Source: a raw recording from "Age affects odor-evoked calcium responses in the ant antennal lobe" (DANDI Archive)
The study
The authors image the antennal lobe of living clonal raider ants (Ooceraea biroi) to ask whether odour coding differs between young, nurse-like ants (about two weeks old) and older, forager-like ants (about two months old). Ants get five general odorants, two alarm pheromones or paraffin oil solvent; odours are at 3% or 48%.

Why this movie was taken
It is one recording of that collection, not chosen for what it shows. A 60-day-old worker (clonal line B; ie1-DsRed, ObirOrco-QF2, 15xQUAS-GCaMP6s) is given 48% 3-hexanone, a general odorant, triggered from 2.4 to 7.4 s. GCaMP6s reports calcium in Orco-positive olfactory sensory axons in the glomeruli. Right lobe; up is lateral, right is anterior, though the picture may be rotated or mirrored. Top row: mean of 4 planes 25-70 µm deep; bottom: 4 planes 85-130 µm deep; other glomeruli are missed. Left: fluorescence. Right: dF/F against the first 3 volumes (dark grey none, brighter a rise, black a fall). 40 volumes, 1.21 s apart, 0-47.18 s; 0.385 µm per pixel. Planes were aligned only in x and y, so depth shifts can cause flicker or lobe-wide mottling; slow dimming can be bleaching.

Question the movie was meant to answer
Does calcium in the glomeruli change around the 3-hexanone stimulus and, if so, where, when and for how long?

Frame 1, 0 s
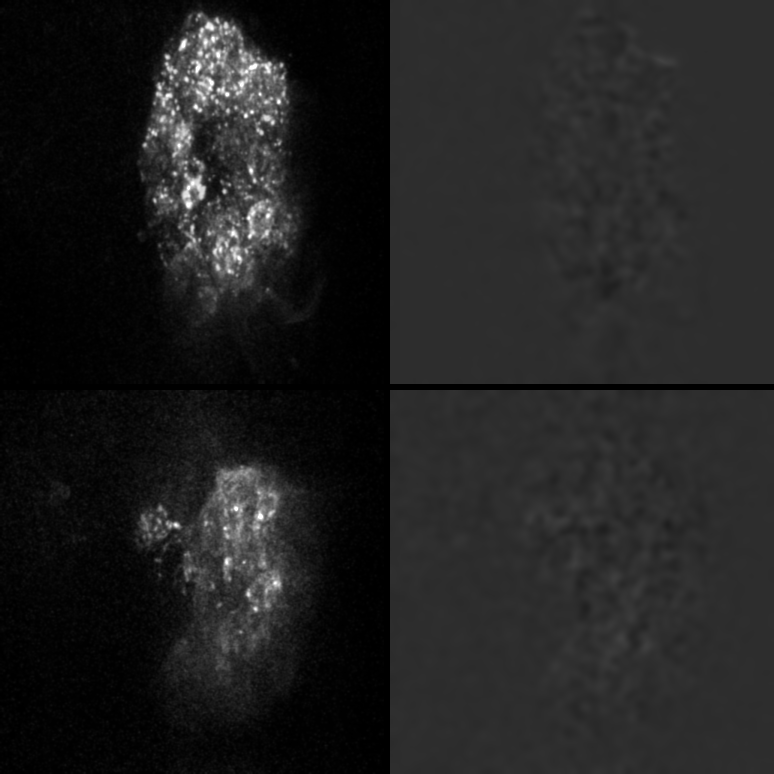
The antennal lobe of this 60-day-old worker is at rest, with its Orco-positive sensory axons carrying only baseline calcium before the odour arrives. Each axon runs from an olfactory neuron in the antenna. In insects generally, neurons with the same receptor converge on one glomerulus, where they contact projection neurons and local interneurons; clonal raider ants have roughly 500 glomeruli. Odorant opens receptor-Orco cation channels, spikes travel to the terminals, and calcium enters there to drive transmitter release. GCaMP6s reports that presynaptic calcium, the lobe's input rather than its output, and its slow decay will outlast the spiking.

Resting fluorescence already outlines packed glomeruli in the shallower planes, some as ring-like terminal fields, and in the deeper planes a compact glomerulus set apart from the main cluster. The bright puncta are probably axonal swellings or accumulated sensor, so brightness here need not mean activity. The dF/F shows only fine-grained mottling with no glomerulus standing out, although this volume belongs to its own baseline, so a nearly flat map is expected.

The 3-hexanone, triggered at 2.4 s, will test whether a general ketone recruits a few glomeruli, as a sparse code predicts, or many, since 48% is a strong dose.

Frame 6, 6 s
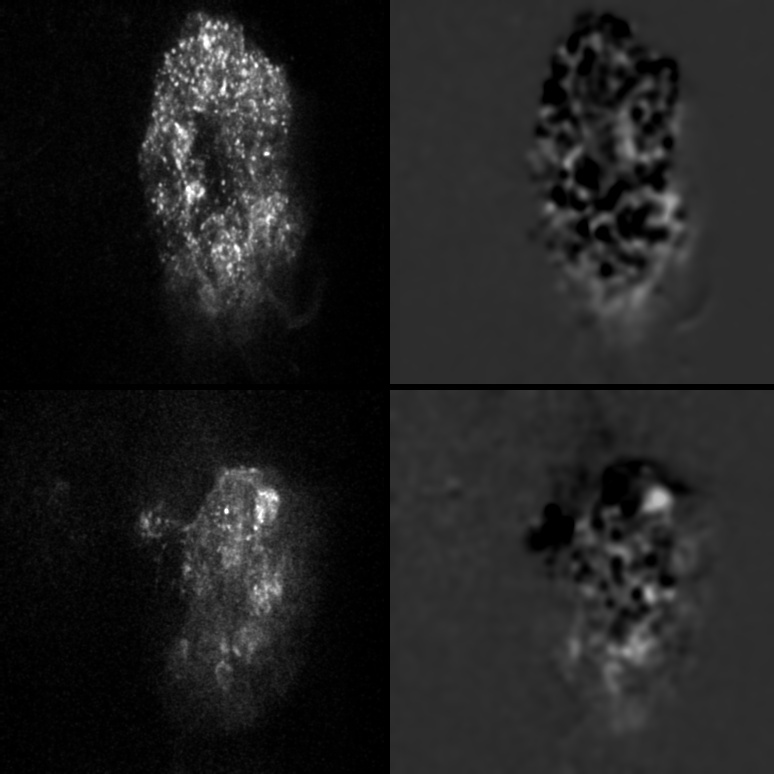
The odour is probably just starting to drive calcium into deep sensory terminals, but the lobe shifts in the same second, probably in depth, and hides most of it. Until about 5 s the resting puncta stay in place and the deep planes stay flat. At 6 s the puncta are abruptly replaced by a different pattern, with rises and falls interleaved through both depth ranges and the isolated deep glomerulus dimmed by about a third. Odour inhibition would be expected to follow glomerular borders rather than rearrange puncta. Muscle or gut movement could displace the brain, perhaps provoked by this strong odour, though the timing alone cannot show that.

A deep glomerulus at the lateral-anterior edge is now the strongest rise. Its timing suits an odour response: in another 3-hexanone trial of this ant, with steadier tissue, deep glomeruli also first rise at 6 s, so the vapour probably needs about 3 s to reach the antenna. Still, calcium entry and a new optical section would look alike here. If the original puncta return while it stays bright, calcium becomes the likelier cause. The weak rise at the nominally medial end of the shallow planes at 4-5 s is poor evidence of recruitment, because that tip flickers by similar amounts before odour could arrive in other trials of this ant.

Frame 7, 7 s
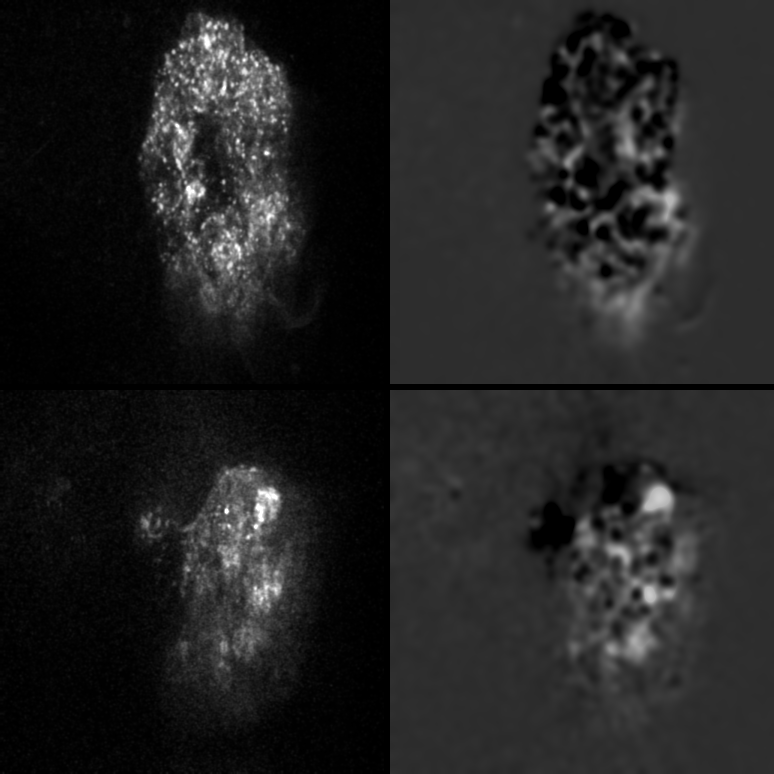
Calcium is probably still rising in the sensory terminals of the deep lateral-anterior glomerulus while 3-hexanone is on. Between 6 and 7 s most shallow puncta and the bright deep punctum beside this glomerulus hold their places, so the lobe seems to have settled at its new depth. Yet this glomerulus brightens and its rise fills out into a compact, glomerulus-sized patch. Continued receptor firing, with GCaMP6s summing calcium over a second or so, would produce that growth. Its rise at 6 s still mixes displacement with calcium, so the full amplitude is not a measure of response.

A smaller spot farther medially along the deep anterior edge also strengthens, perhaps a second recruited input. The more medial deep rises are less certain: some gather into a patch while others fade and the texture there changes, suggesting residual movement. The isolated deep glomerulus remains dim, and the shallow mosaic of rises and falls barely changes, as a lasting shift in depth predicts.

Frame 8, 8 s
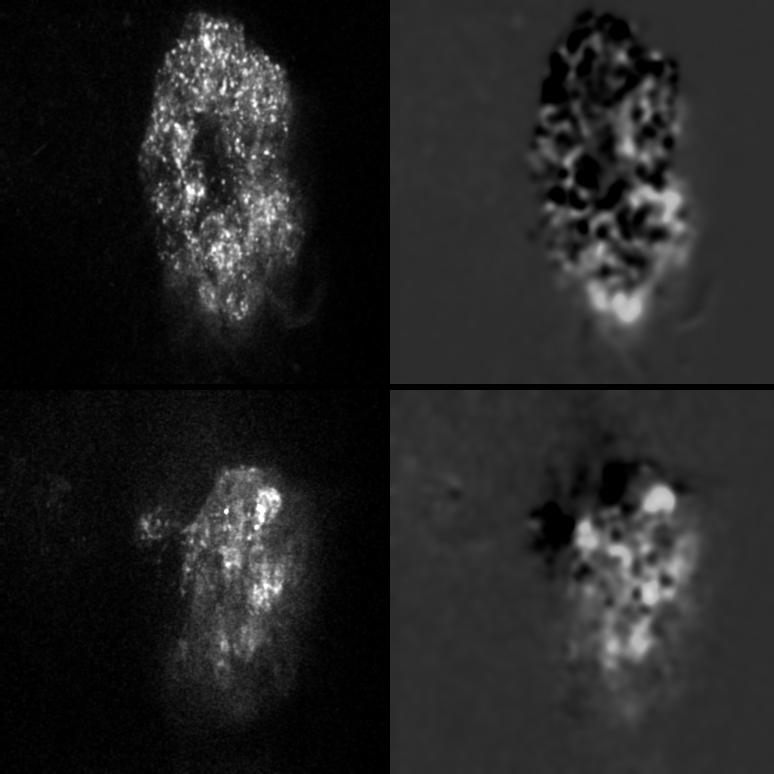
Calcium is probably still rising in several deep sensory inputs, and the largest shallow change is probably displacement. Between 7 and 8 s the anterior rise medial to the lateral-anterior glomerulus grows from about 30 to 50%, and central and more medial deep patches strengthen too, while the tissue holds roughly the same section. The lateral-anterior glomerulus itself stays bright but hardly grows, perhaps nearing its plateau. A new compact rise appears beside the still-dim isolated glomerulus.

At the medial end of the shallow planes, two neighbouring glomeruli turn from diffuse haze into compact, punctate terminal fields with a strong rise. One of them more than doubles its gain within one volume. Their puncta sharpen and a nearby curved fibre fades at the same time, so a small local change in depth probably brought them into the section. This tip was already flickering at 4-5 s, before the deep inputs rose, so its earlier brightening does not favour odour.

The trigger ended at 7.4 s, but lingering 3-hexanone, or GCaMP6s lagging behind earlier spiking, could account for the late deep increase without a separate odour-off response.

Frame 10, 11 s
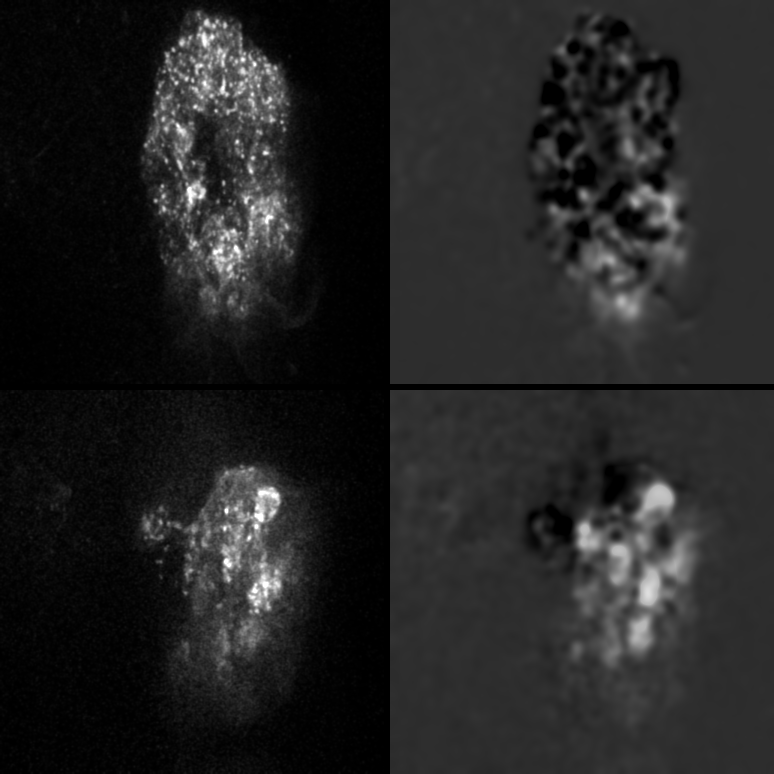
Calcium in several deep sensory inputs probably stays raised about 4 s after the trigger ended, and some are still gaining. The lateral-anterior rise holds at about 65-70%, keeping its place while puncta elsewhere rearrange, and the anterior rise medial to it grows from about 50% at 8 s to 65%. Central and more medial patches have become compact and glomerulus-sized. In a steadier 3-hexanone trial of this ant the medial anterior, central and more medial patches rise over the same seconds, so most of these are probably recruited inputs rather than new tissue in the section. Lingering 3-hexanone, continued receptor firing and slow GCaMP6s decay could all contribute.

Movement still distorts their size. The lateral-anterior terminals look more ring-like, new puncta appear among the medial patches, and the isolated glomerulus regains a ring of terminals and a visible connecting fibre, signs that the lobe has moved again. The two shallow medial glomeruli lose about half of their rise by 10 s, as their puncta blur, and barely change at 11 s. GCaMP6s usually takes longer to lose so much signal, which fits displacement as the cause of their burst at 8 s.

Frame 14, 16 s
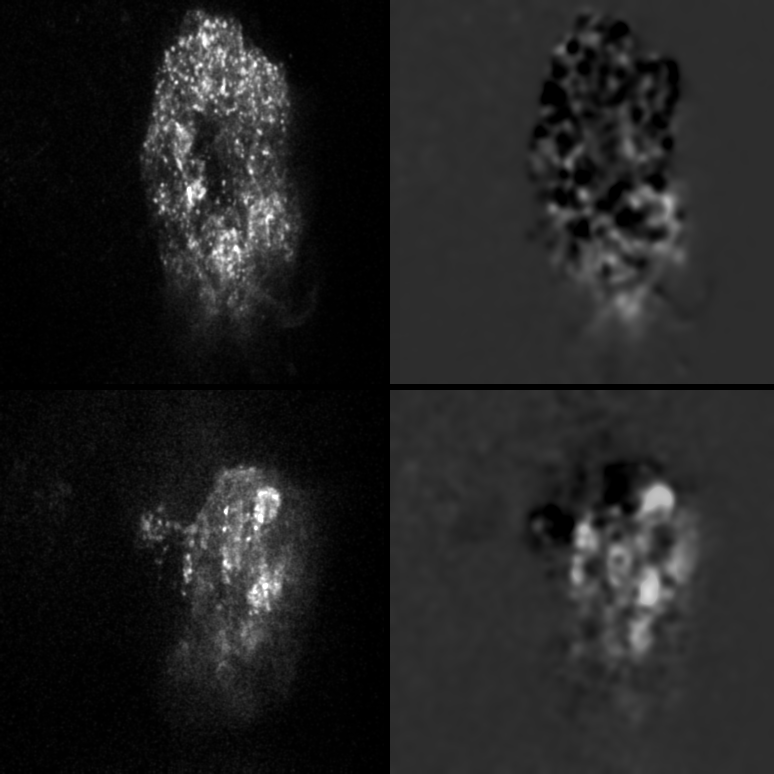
Calcium is probably starting to fall in the central deep sensory terminals, while both anterior inputs stay strongly raised almost 9 s after the trigger ended. The central patch thins to a ring with a dimmer core and drops from about 57 to 37% between 12 and 16 s, and the most medial compact rise weakens after 12 s. Both decline over the same seconds in a steadier 3-hexanone trial of this ant, which favours clearance as receptor firing wanes. The lateral-anterior rise slips only from about 69 to 63%, and the anterior rise medial to it stays near 60%. That is too long for GCaMP6s decay alone, so their receptor neurons probably keep firing, perhaps in lingering 3-hexanone. The steadier trial shows similar persistence in the medial anterior input, so a depth offset need not explain it.

A beaded row of terminals on the posterior edge, faintly visible from the start, begins to brighten at 15 s and is almost half above baseline by 16 s. The other deep inputs do not jump with it, so this may be late calcium entry in one axon population.

The shallow medial pair blurs at 12-13 s, sharpens at 15 s and blurs again at 16 s, further evidence that repeated movement drives its apparent rises.

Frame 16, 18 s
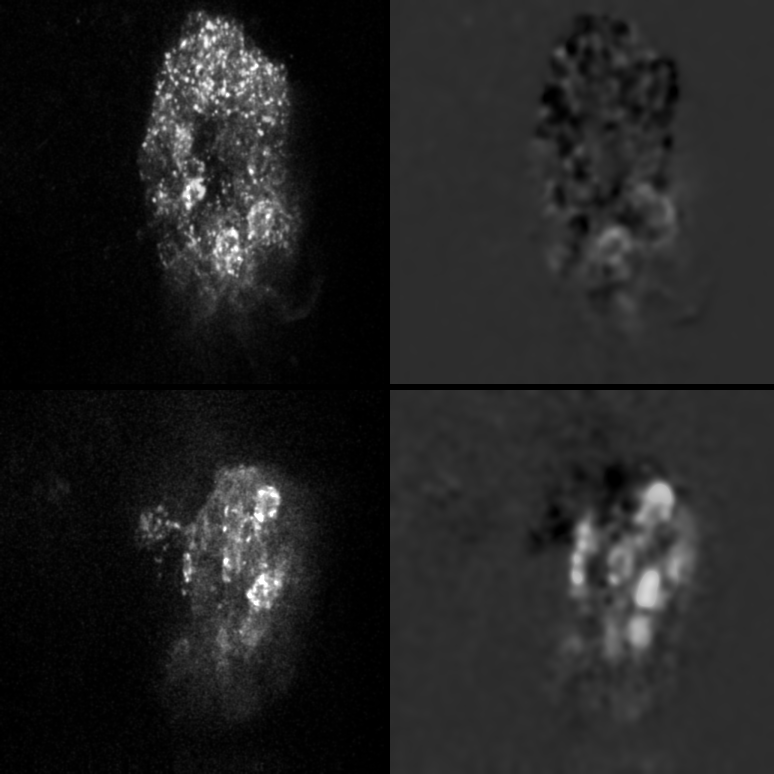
The lobe is moving back toward its original depth, and calcium is still raised in several deep sensory inputs about 10 s after the trigger ended. The shallow mosaic fades sharply between 16 and 17 s and further by 18 s, while the isolated deep glomerulus loses more than half of its 6 s dimming. Yet the lateral-anterior rise persists at about 60%, and two compact rises farther medially along the anterior side fill out, the stronger to almost 70%. This is the test I set at 6 s, and it favours calcium. The central patch does not recover with the return, which fits its having begun to clear.

The beaded posterior row keeps strengthening, to about 70% above baseline, even as the section approaches the original one. Displacement should have weakened it, so calcium in these terminals is the likelier cause.

With the mosaic reduced, weak rings stand out around two larger shallow glomeruli just lateral to the flickering medial pair, which is itself back near baseline. In honeybees, sensory terminals concentrate in the glomerular rim, so rings could mark active axons, or edges still slightly misaligned. Remaining dark shallow puncta show that the return is incomplete.

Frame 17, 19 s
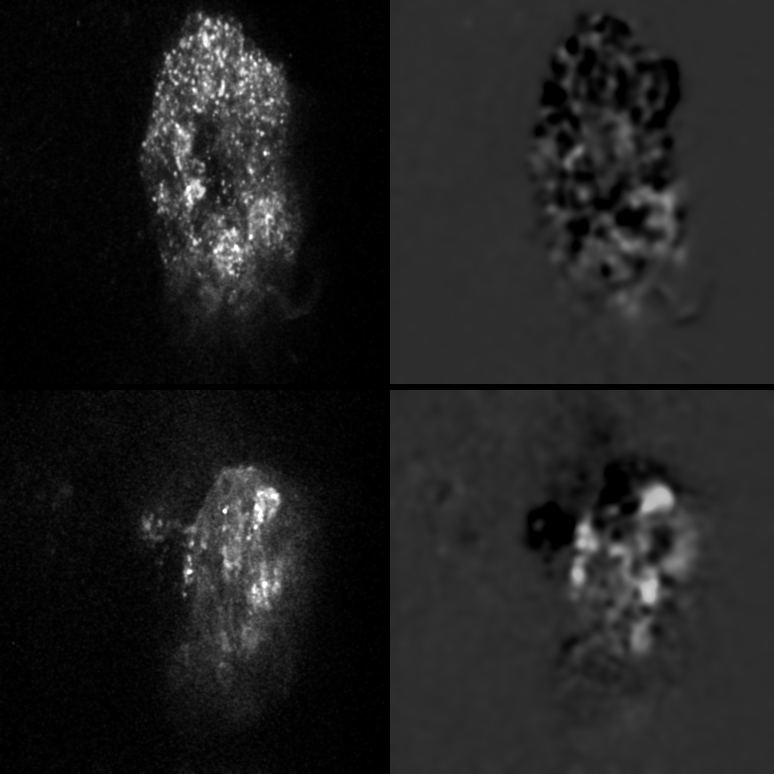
The lobe has probably been displaced again, so the return toward its original depth that I described at 18 s did not hold. Within one volume, the isolated deep glomerulus loses most of its fluorescence, the shallow mosaic of rises and falls returns, and the rings around the two larger shallow glomeruli break up. The deep tissue also turns streaky where discrete terminals had been, suggesting a different section or movement during the scan.

The two compact rises farther medially along the deep anterior side shrink and weaken at the same moment, to about half. This need not mean that their receptor neurons stopped firing: calcium clearance would not be expected to dim the isolated glomerulus and rearrange shallow puncta so abruptly.

The deep lateral-anterior terminals lose only a little of their rise and stay strongly raised about 12 s after the trigger ended. Their signal now spans both the near-baseline and displaced sections, which still favours raised calcium, perhaps sustained by lingering 3-hexanone, though its size remains unreliable.

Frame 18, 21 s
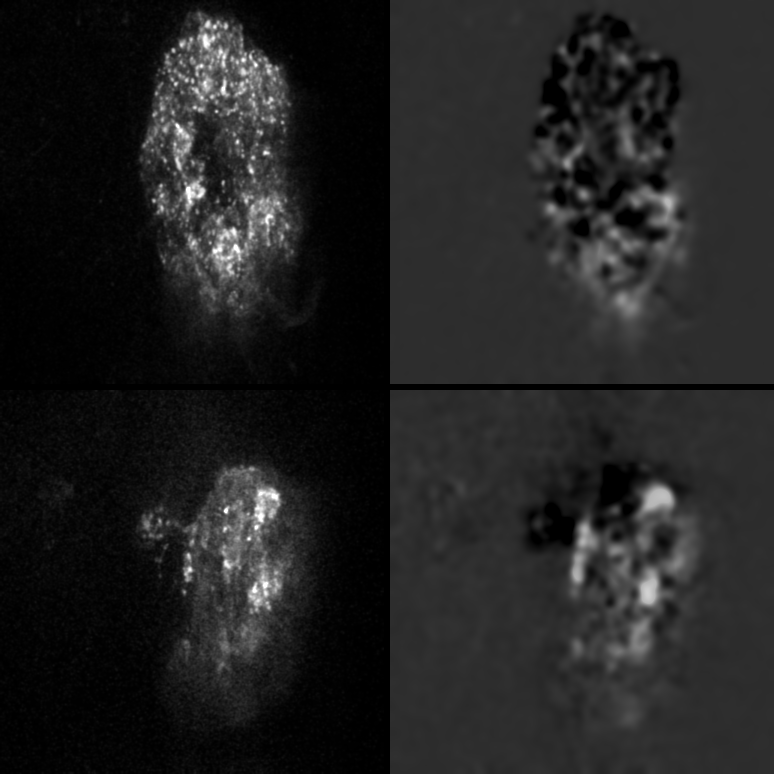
The lobe has probably settled again, still away from its original depth, with calcium apparently raised in the same deep sensory inputs about 13 s after the trigger ended. The isolated deep glomerulus regains part of its ring and loses some of its apparent dimming, while nearby deep tissue resolves from streaks back into discrete terminals. This suggests that part of the abrupt change at 19 s was movement during the scan, although the persistent shallow mosaic shows that displacement remains.

The deep lateral-anterior terminals hold their level of 19 s, about 54% above baseline, but they have lost nearly a quarter of their 10 s rise, so clearance may have begun. The stronger anterior rise medial to them regains part of what the displacement took, from about 32 to 42%, a change that follows the tissue rather than new firing. Lingering 3-hexanone could keep both sets of receptor neurons active.

Signal strengthens modestly at the medial end of both depth ranges. This includes the region that brightened near 4 s, but renewed calcium entry is a weak explanation: the fall along the nearby curved fibre vanishes at the same time, pointing to local movement.

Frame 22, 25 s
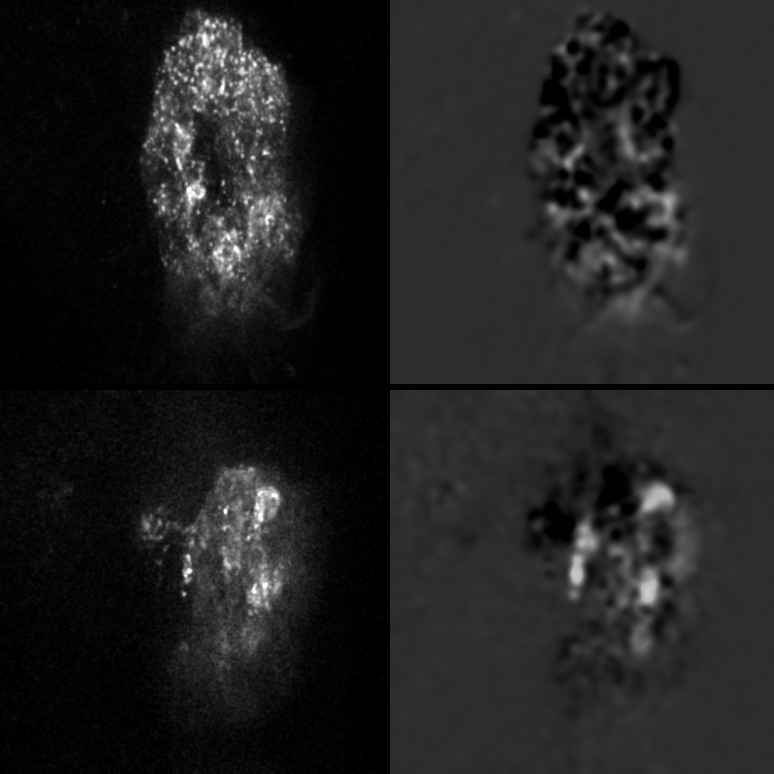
Calcium is probably falling slowly in both deep anterior inputs, seen now because the lobe holds its steadiest position since the displacement. Between 22 and 25 s the shallow mosaic and the dimmed isolated glomerulus barely change, yet the lateral-anterior rise slips step by step from about 54 to 44% and the anterior rise medial to it from about 46 to 32%. A fixed depth offset would give a level signal, so this points to clearance as receptor firing wanes. It is far slower than GCaMP6s decay, so some firing probably continues almost 18 s after the trigger ended, perhaps in lingering 3-hexanone.

The beaded posterior row does the opposite: its lower beads strengthen by 22 s, to about twice their baseline, and stay bright. With the section this steady, a slight shift is a weak explanation, and slow calcium entry confined to this small terminal field is likelier. Whether 3-hexanone causes it is doubtful so long after the trigger.

The weak, broad rise at the deep medial end fades over these seconds and the shallow medial tip brightens and dims between volumes, which fits movement rather than renewed calcium entry at the tip.

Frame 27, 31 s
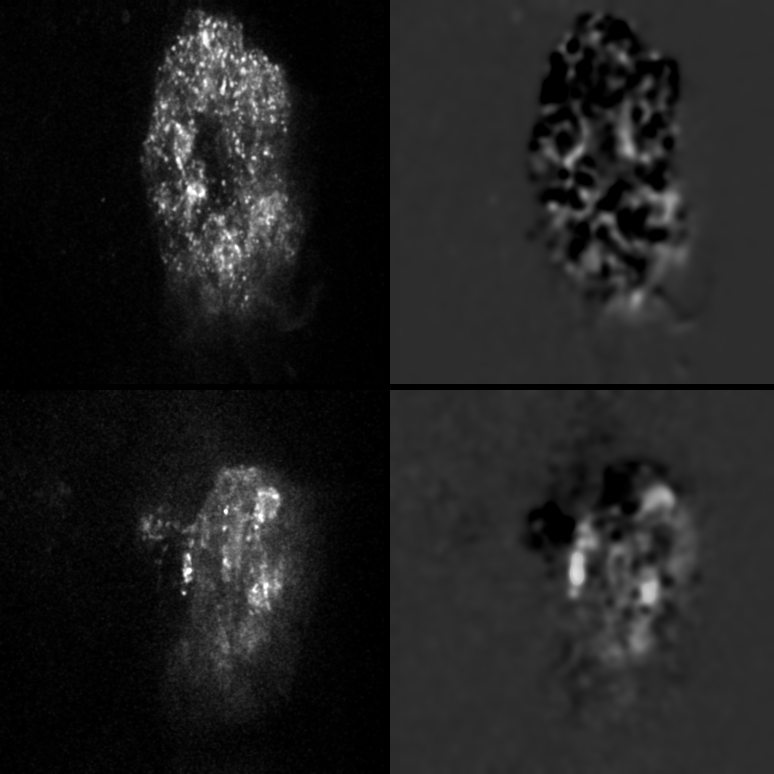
Calcium in the deep lateral-anterior terminals is probably still falling gradually almost 24 s after the trigger ended. Their rise has gone from about 44% at 25 s to 33-38% at 30-31 s, in small successive losses, as expected if receptor firing wanes slowly and calcium is cleared.

The tissue also slips at 29 s. The isolated glomerulus darkens, the puncta of the shallow medial pair blur, and the anterior rise medial to the lateral-anterior terminals narrows and halves within one volume, then recovers to about 32% by 31 s. A drop and return this fast follows the section rather than firing, so that input's true level is close to what it was at 25 s.

The beaded posterior row climbs further and at 31 s is about twice its baseline, so not every deep input weakens and its late calcium rise continues. The deep medial tissue goes from a faint fall to a weak, patchy rise by 30-31 s. Newly recruited axons are unlikely this late, and the same slip in depth could explain it. Both main anterior rises remain clearly above baseline, so neither has finished recovering.

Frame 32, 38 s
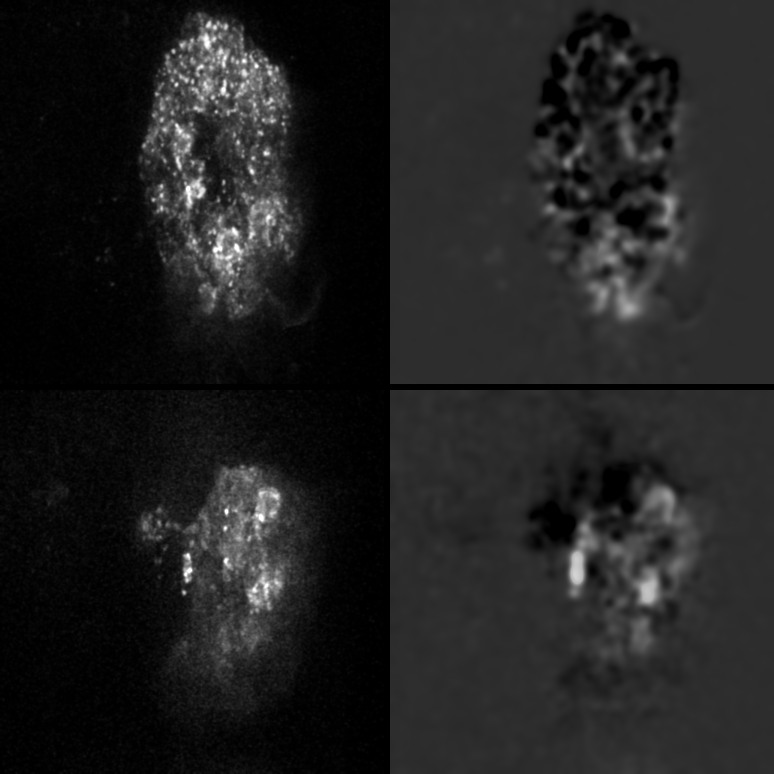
Calcium in the deep lateral-anterior terminals continues its slow fall, about 30 s after the trigger ended. Their rise is down to about 31%, less than half of the 10 s value, and has thinned to a ring. The anterior rise medial to them holds near 34%, about half of what it was in the similar, near-baseline view at 18 s, although part of that difference may be displacement. Both inputs therefore seem to be clearing, far more slowly than GCaMP6s itself, which suggests receptor firing that fades as 3-hexanone leaves. The beaded posterior row stays at about twice its baseline and has levelled off.

The shallow mosaic of falls has softened, suggesting a partial return toward the original depth. The isolated deep glomerulus is still dim, so the return is uneven or incomplete.

The shallow medial pair brightens partly at 33 s, fades, then sharpens abruptly at 38 s into punctate terminal fields as the deep medial patches flicker. This repeats its earlier movement-linked behaviour, so a new odour response is unlikely.

